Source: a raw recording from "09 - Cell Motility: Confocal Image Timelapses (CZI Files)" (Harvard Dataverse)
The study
Live cells carrying a constitutive red reporter were filmed in hydrogels (3D culture inferred) under three conditions, Control, Stiff and CondMed (inferred: untreated, gel stiffening, conditioned medium). Species, cell type and gel composition are not stated.

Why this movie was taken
It is one of many recordings made for cell tracking, with three gels per condition, three fields per gel and four sessions. This one is CondMed, gel 1, field 2, first session. Left (grey): red reporter, maximum projection of 27 planes (nominal step 5.67 µm). Right: the same signal in red over brightfield (grey, middle plane only), used to track gel drift. Both panels show one 639 µm field, 1.07 µm/pixel, 10x/0.30. 11 frames, 1 h apart, labelled hours 2-12; what hour 0 marks, and treatment timing and dose, are unknown. Contrast is fixed within the movie; the brightest parts saturate. Drift is uncorrected, so motion shared by the whole field is gel or stage drift. Cells may brighten or fade by changing depth, and brightfield objects without red may still carry the reporter. Large round brightfield outlines are unidentified.

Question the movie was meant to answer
Do the cells move or change shape over these hours, and how, once shared drift is set aside?

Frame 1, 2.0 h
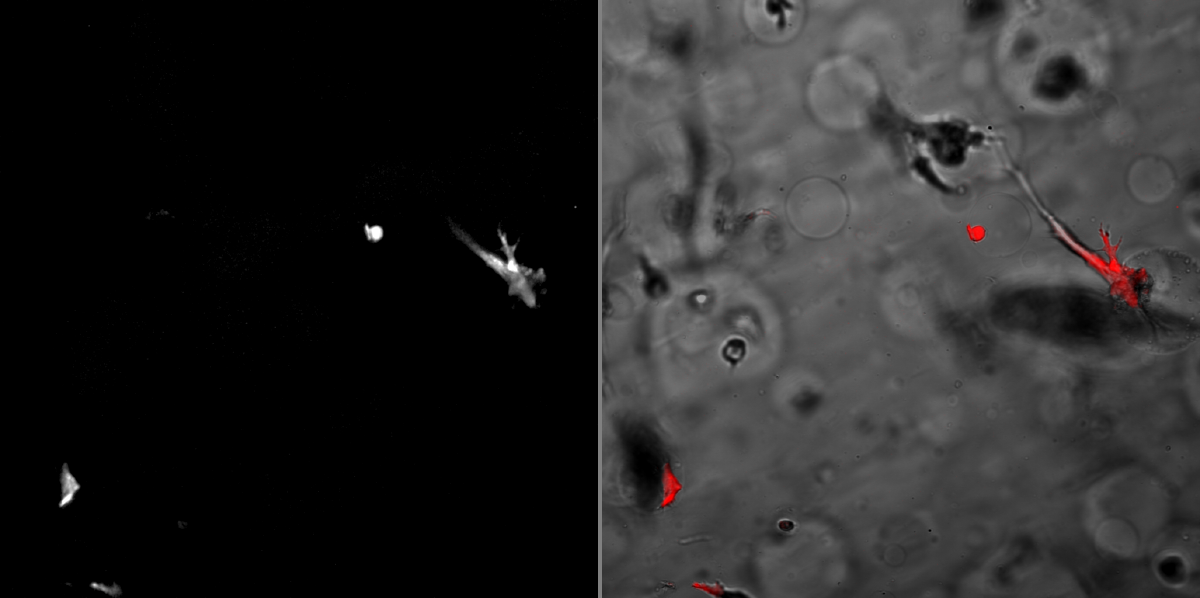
These are living cells embedded in what is probably a 3D hydrogel. A constitutive reporter fills them, so it shows their shape rather than any signalling state. In other 3D cultures, a cell moves by extending actin-rich protrusions, gripping the matrix through integrins and pulling its body forward with actomyosin, and it often must squeeze through or degrade the gel. Conditioned medium carries factors secreted by other cells, which could alter any of these steps. Whether it does so here can only be judged against the Control gels.

At 2 h the few bright cells are already in different states. The largest is spread and polarised: its reporter-filled body and tapering process span about 130 µm, with a forked side branch and a ragged, lobed end, so it has probably gripped the surrounding matrix. In brightfield its process continues toward a dark cell-like mass carrying little reporter, which could be a neighbour or part of the same structure. A compact cell nearby, roughly 20 µm across, is nearly round with one small projection; it may be weakly attached, newly rounded or dying. A wedge-shaped cell lies beside a dark, out-of-focus body, and a slender one lies near the field's edge. Round outlines are already part of this setting: the compact cell sits just inside the rim of a faint one about 70 µm wide, the wedge-shaped cell lies within another, and the large cell's ragged end meets a third, all in projection. Shape alone does not show which cells are migrating.

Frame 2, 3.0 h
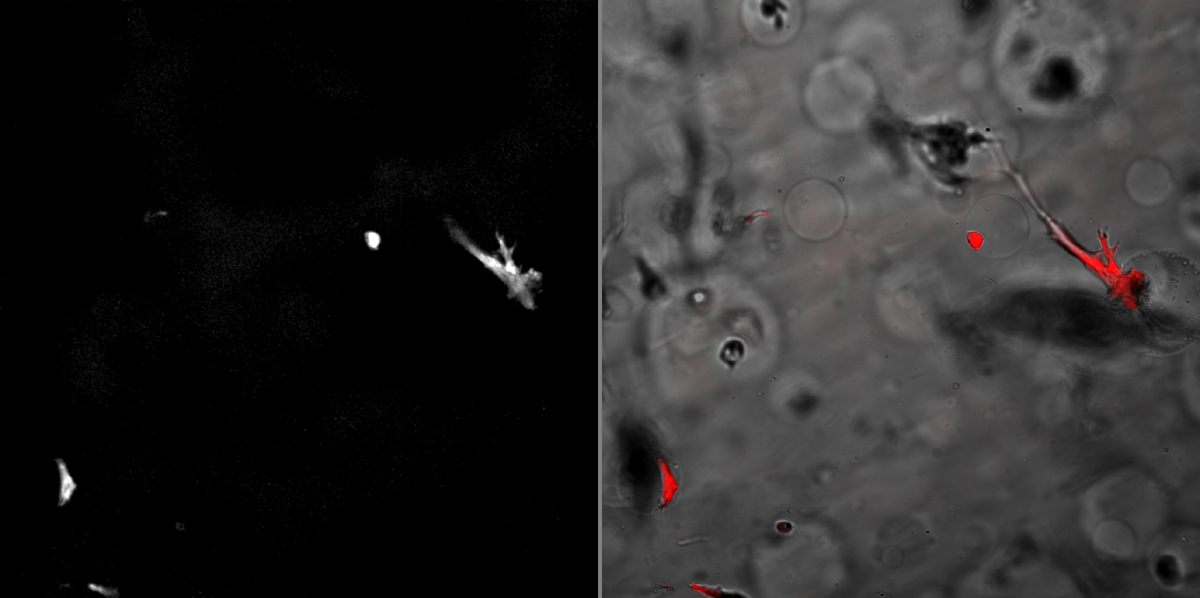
The compact cell is the clearest mover. Once the small shared drift is set aside, it has shifted roughly 5-6 µm, staying close to the inner rim of the round outline, which has not itself moved. The small projection it carried at 2 h is gone, leaving a smooth, bluntly pointed body. The shift was mostly away from the side where the projection sat, so this may be a rear tail pulled in by actomyosin contraction, or a bleb drawn back in. A passive local shift is also possible. The change in outline makes a living cell more likely, but does not exclude a dying one.

The large cell stays anchored: its long process, lobed end and forked side branch all keep their places in the gel. Reporter becomes detectable about 15 µm farther along the process, but brightfield already showed that stretch, so the tip has not grown; cytoplasm flowing in or a small change in imaged depth could light it. The dark mass near the far end changes outline, its lower extension becoming shorter or leaving focus. The wedge-shaped cell lengthens by about 6 µm at its upper end while hardly narrowing, probably extending along its long axis rather than travelling.

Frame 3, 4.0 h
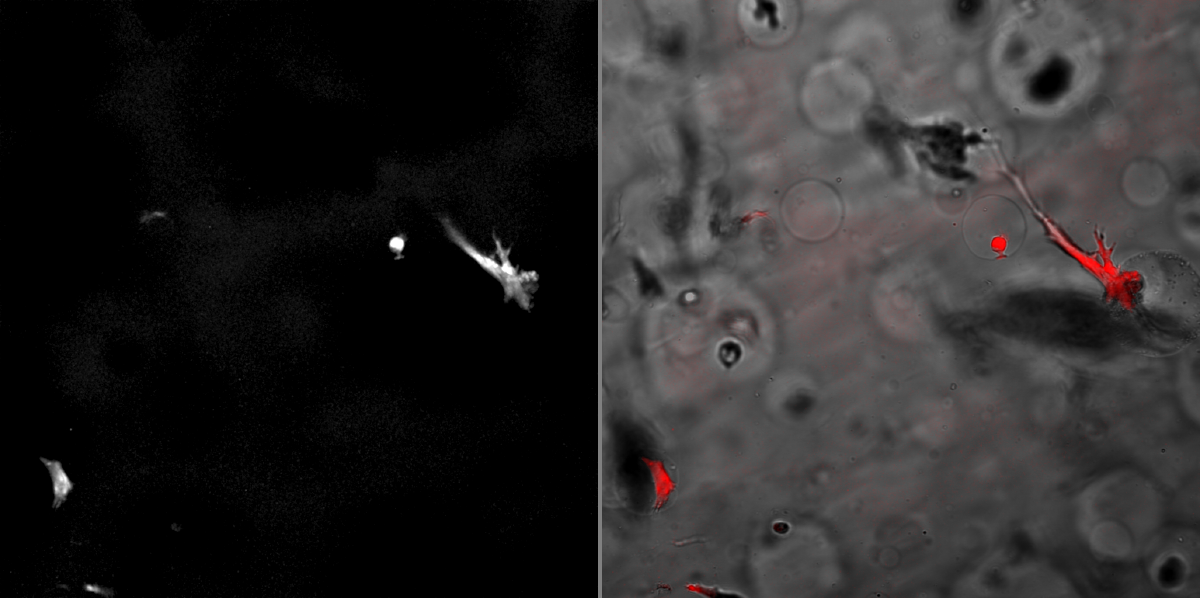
The compact cell is now travelling. After removing the small shared drift, it has moved about 30 µm in an hour, several times farther than in the previous interval, toward the large cell's process. No other marked cell or nearby gel feature makes this jump, so a local passive shift is less likely, as is a dying cell, though neither is excluded. The move carries it from one side of the round outline to its lower interior, so in projection it has crossed the enclosed space rather than entered it from outside; its depth relative to the outline is unknown. Its body has become rounder and has a new thin stalk whose flared foot reaches the rim, to the side of its path, perhaps gripping the boundary or probing it. A round body moving this fast suggests contractile, amoeboid-like migration, or passage through a soft or fluid-filled space.

The wedge-shaped cell broadens, and its upper end reaches roughly 13 µm across the dark body, probably as a new protrusion. The large cell still holds its ground, changing only small lobes and a short spur at its ragged end. Reporter again becomes visible about 10 µm farther along its fixed process, so the lit length is not a measure of how far the cell has moved.

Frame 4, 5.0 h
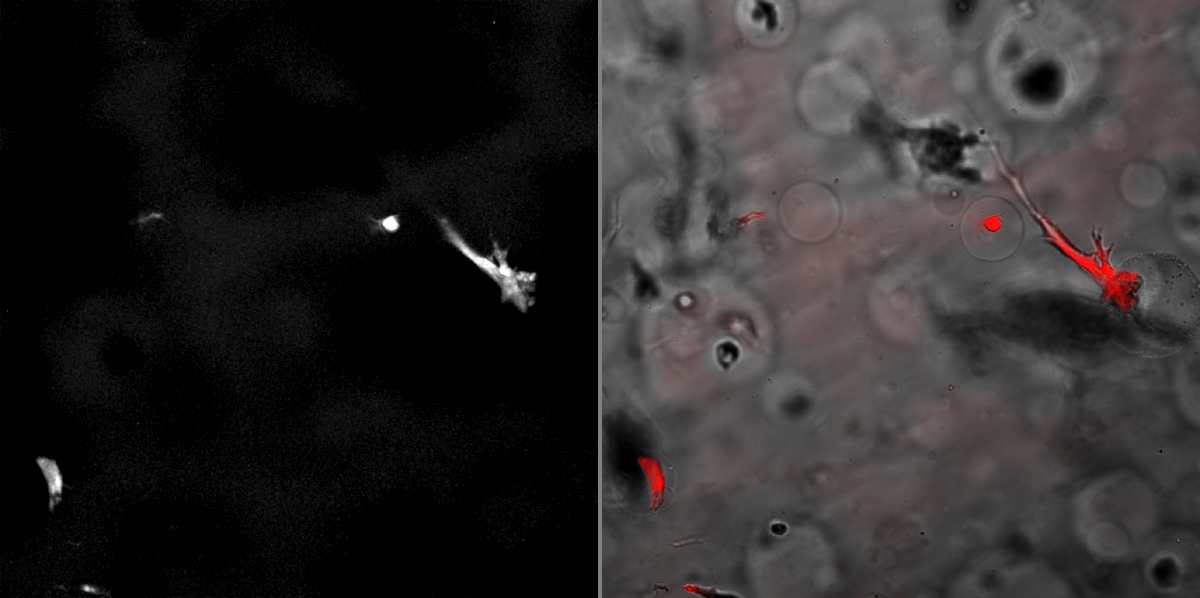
The compact cell keeps migrating and reorganises its grip on the way. It covers about 20-25 µm after drift is removed, a little less than in the last interval, now running roughly alongside the large cell's process toward the dark mass. A second directed step strengthens the case for active migration. Its flared stalk is gone, and a faint, wispy extension of about 15 µm lies to the side of its path, away from the large cell, so protrusions probably form and retract within an hour without setting its direction. It is now near the middle of the round outline's projection, so a soft or fluid-filled space remains possible.

The wedge-shaped cell draws in its outer corner by roughly 8 µm while its ends stay put. A thin strand remains where the corner was, running to the rim of the surrounding outline, probably a retraction fibre still stuck there. The new upper protrusion has held and filled out. The large cell remains anchored. Its side branch loses reporter from the tip but keeps its length in brightfield, so the branch has not been pulled in.

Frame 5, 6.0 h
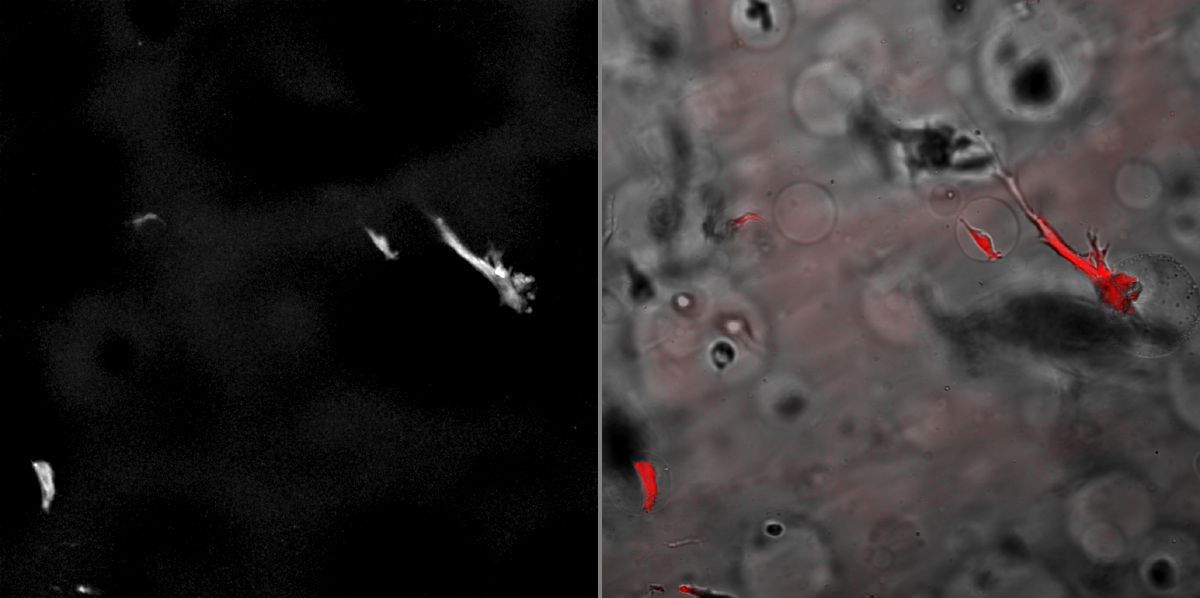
The compact cell has switched from a round to a spread, polarised form, which strongly favours a living cell. Within an hour it stretches from roughly 18 µm across to about 45-50 µm long, with one tapering end and one hooked foot. It has probably gained grip at both ends, with actin-driven extension pulling against contraction. Its lower saturation fits the reporter spreading through a thinner body, though a depth change would dim it too. The amoeboid-like mode suggested at 4 h now looks like a transient phase. After drift is removed, its centre moves about 20 µm, but away from the dark mass, so its path has turned and part of this shift may simply be lopsided spreading. Its two tips reach opposite parts of the round outline's rim in projection, so it may bridge the enclosed space or lie along a curved boundary above or below it; depth remains unresolved.

The wedge-shaped cell's thin side strand is no longer visible, and its frayed lower end is more compact, consistent with retraction fibres releasing or being drawn in. The large cell stays anchored, while its ragged end shows more rounded knobs, possibly blebs. Its side branch again dims without shortening, while more of the process lights up. Brightfield focus changes along the same cell, so the gel is probably drifting in depth as well as sideways.

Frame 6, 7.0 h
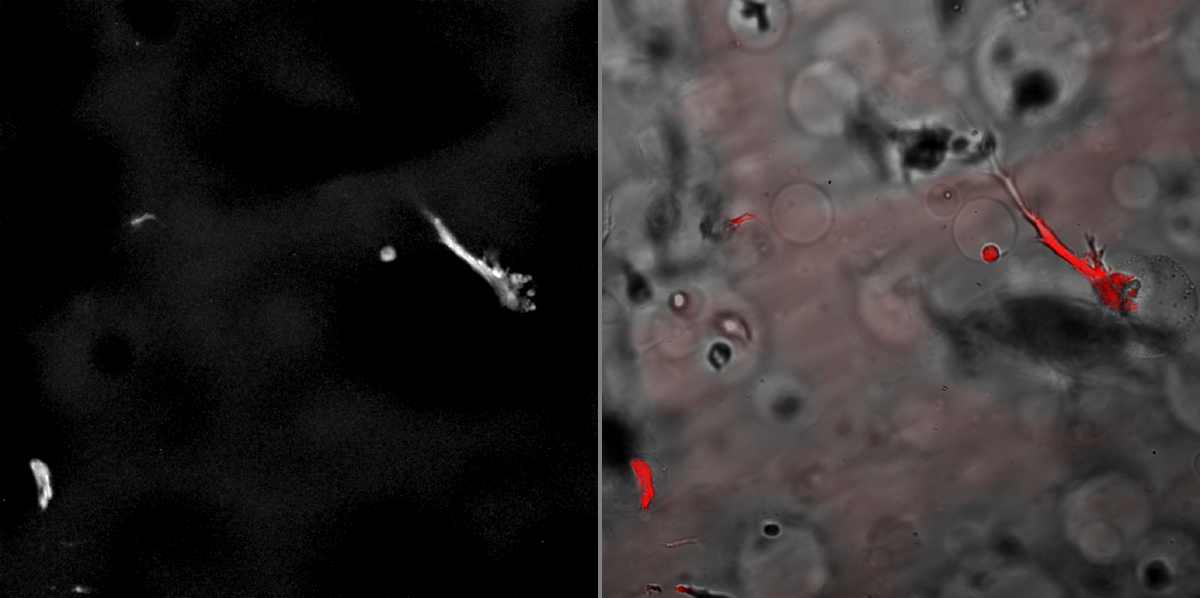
The compact cell has pulled itself back into a ball, roughly 19 µm across, so its spread, two-ended grip lasted no more than two hours. It now lies where its hooked foot was, while the opposite tapering end is gone. The likely explanation is that this end lost adhesion and actomyosin contraction drew the body onto the better-anchored foot. A short spur there may be a remnant of that contact. After drift is removed, its centre moves only about 16 µm, largely explained by this collapse, so its travel looks like cycles of spreading and one-sided release. Rounding before division or early death remains possible. The ball is clearly dimmer than the similarly compact cell at 5 h, so thinning cannot explain its loss of reporter; drift in depth is the likelier cause.

The ball still touches the round outline from inside, strengthening the link to that boundary, though depth is unresolved.

The large cell stays anchored, with its end lobes rearranging and its side branch dimming in place. The dark mass changes from an elongated lobe to smaller clumps at the process tip, by remodelling or focus change. The wedge-shaped cell's outer upper corner becomes blunter, probably through local retraction.

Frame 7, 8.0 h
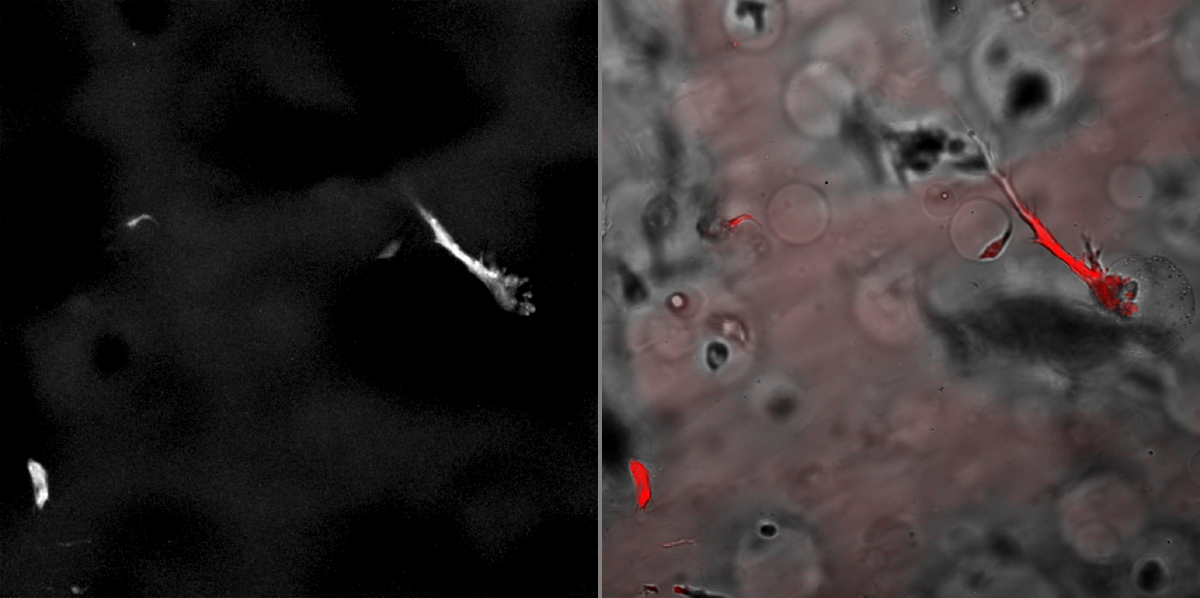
The compact cell has left its ball state and spread again, which weighs against both early death and rounding for division, since a single cell re-emerges. Its reporter-filled body is now a tapered spindle about 30 µm long, and in brightfield a thin dark extension continues from it, curving along the inside of the round outline for roughly 50 µm in total. That match in curvature is the best evidence so far that the cell is using the object's boundary as a surface, probably gripping it and extending actin-driven protrusions along it. The reporter dims sharply; spreading could contribute, but the ball at 7 h was already dim, so a change in depth is probably the larger part. After drift is removed, the lit body shifts only about 7 µm and the whole outline about 14 µm, so this hour goes mainly into re-spreading rather than travel.

The large cell stays anchored while its end knobs regroup. Its brightest part now lies farther along the shaft, although the shaft's outline has not moved. The rounded clumps at its process tip give way to a fine, forked extension, through remodelling or focus change. A second slender cell, in the upper part of the field, keeps brightening without a clear change of form, and the wedge-shaped cell barely changes.

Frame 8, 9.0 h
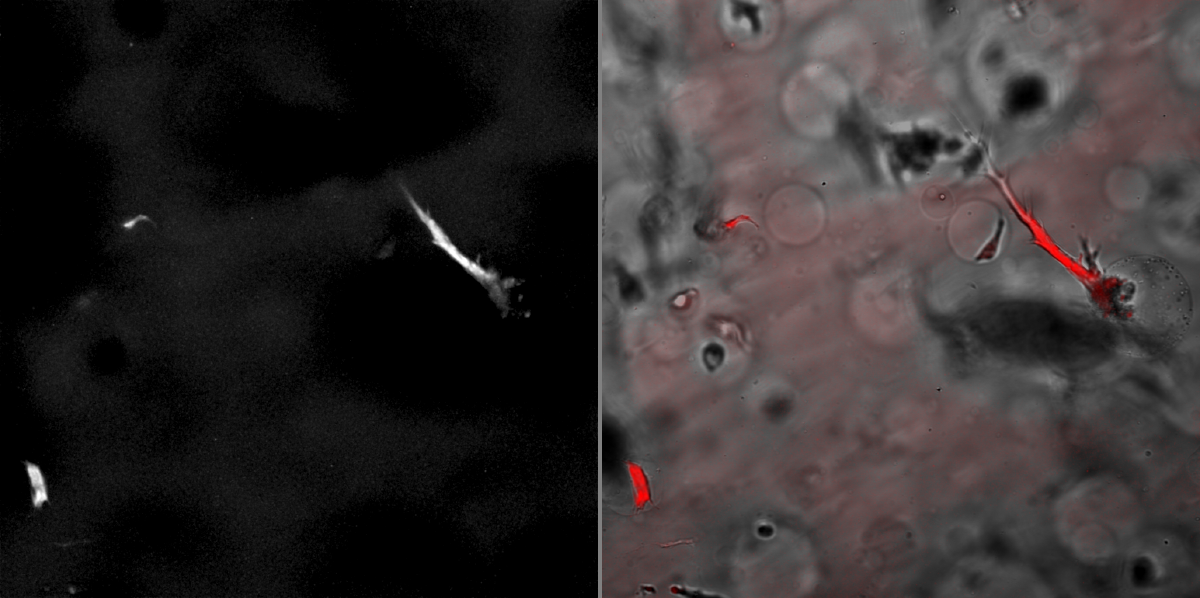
The large cell now changes most at its ragged end. Its shaft stays anchored, but reporter dims across the terminal fan, and the cluster of rounded knobs breaks into a few faint, apparently separate pieces. Dark lobes persist there in brightfield, now with bright, defocused edges, so structure remains where reporter has faded. At the opposite end reporter shows about 15 µm farther up a process that was already present and is now coming into sharper focus. A gain at one end and a loss at the other, matched by focus, is what a tilted cell would show as the gel drifts in depth. Cytoplasm moving from fan to process, or shed fragments, would give a similar reporter pattern but would not explain the focus change.

The formerly compact cell still lies along the inside of the round outline, its dark body roughly 50 µm long, with almost no net travel after drift. Its reporter fades further while the extension persists, so the cell holds its grip; the fading probably reflects depth more than shape.

A round, barely labelled object left of centre has become elongated, pushing out a lobe of roughly 10-15 µm, while a faint reporter haze on its body becomes clearer. It is probably a cell starting to protrude; a large bleb is also possible. The wedge-shaped cell only narrows slightly.

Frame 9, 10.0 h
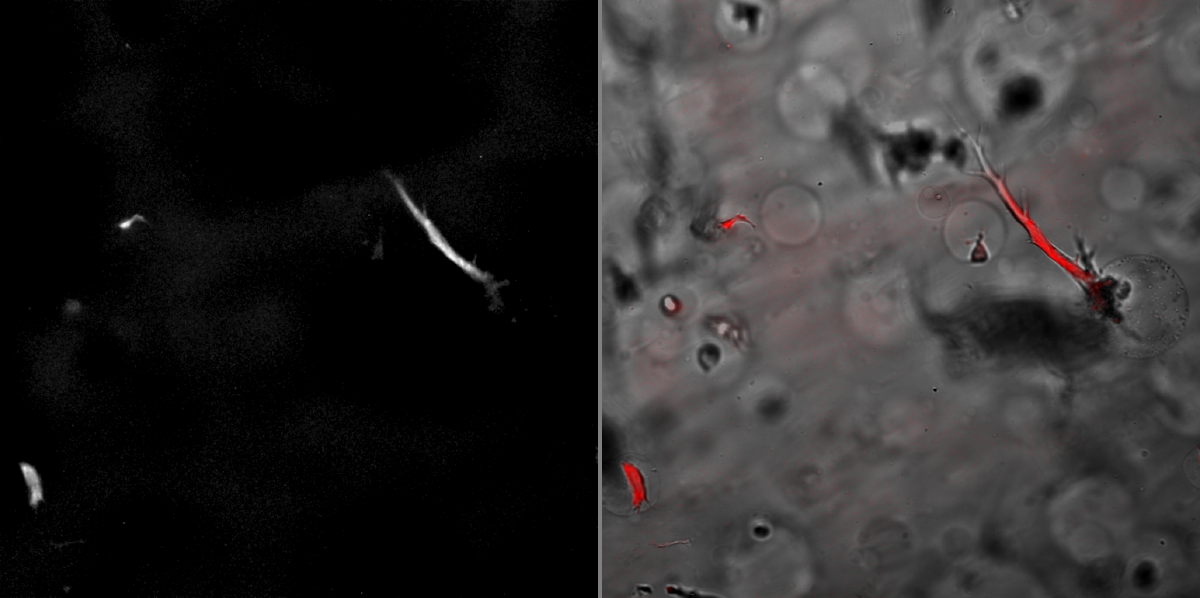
The formerly compact cell has let go of most of its grip and drawn itself in again, repeating the one-sided release seen at 7 h. The upper extension that ran along the round outline has shrunk to a thin stalk, while the lower end stays nearly in place. That end now carries a wedge-shaped body, with the whole cell, stalk included, roughly 30 µm long. After drift, its centre shifts about 12 µm toward this foot, so contraction probably pulled the body there.

The large cell's shaft stays anchored, but its terminal fan shows less reporter and most of the faint pieces have faded, although brightfield still shows the lobes. Reporter now reaches about 15 µm farther along the opposite process, which brightfield already showed and which keeps sharpening. This again fits a tilted cell drifting through the imaged depth better than cytoplasm flowing from fan to process. The background haze also drops this hour, so a field-wide dimming adds to the fan's loss. The fine side branches near the process tip are sharper, so some may be new protrusions and others may only have come into focus.

The round object that pushed out a lobe is compact again, so that protrusion was transient, whether a bleb or failed spreading. The wedge-shaped and upper slender cells barely change shape; the slender cell at the field's edge has almost lost its reporter while its dark outline persists.

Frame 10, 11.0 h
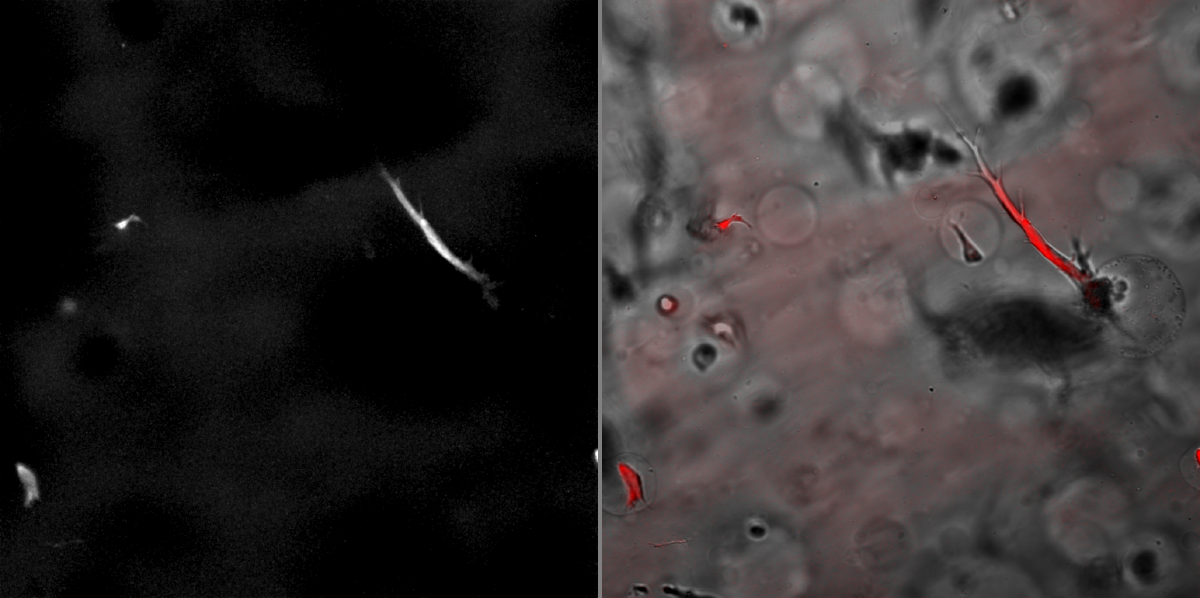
The formerly compact cell is extending again, so after its pull-back at 10 h it has begun another spreading phase. Its lower foot hardly moves once the small leftward drift is removed, while the thin stalk becomes a tapered extension, taking the dark body to about 45 µm. Actin-driven growth from a held foot is the likely mechanism. The foot stays near the rim of the round outline, but the extension now crosses its interior in projection, so rim-following is not its only mode. Reporter has almost vanished although the outline remains clear in brightfield. Its bright, defocused edges suggest that the cell is leaving the imaged depth; true loss of reporter or shadowing cannot be excluded, but neither is needed.

The large cell's shaft stays anchored. Its terminal fan stays dim as reporter becomes visible about 14 µm farther toward the opposite tip. The side spine on the shaft carries more reporter but keeps its length in brightfield. This hour the background haze rises again while the fan does not recover, so the fan's loss is not just field-wide dimming; the gel's drift in depth still accounts for both ends. The wedge-shaped cell keeps its brightfield outline while fading, and the round object brightens without a new lobe. The marked cell appearing at the right edge may simply have drifted in.

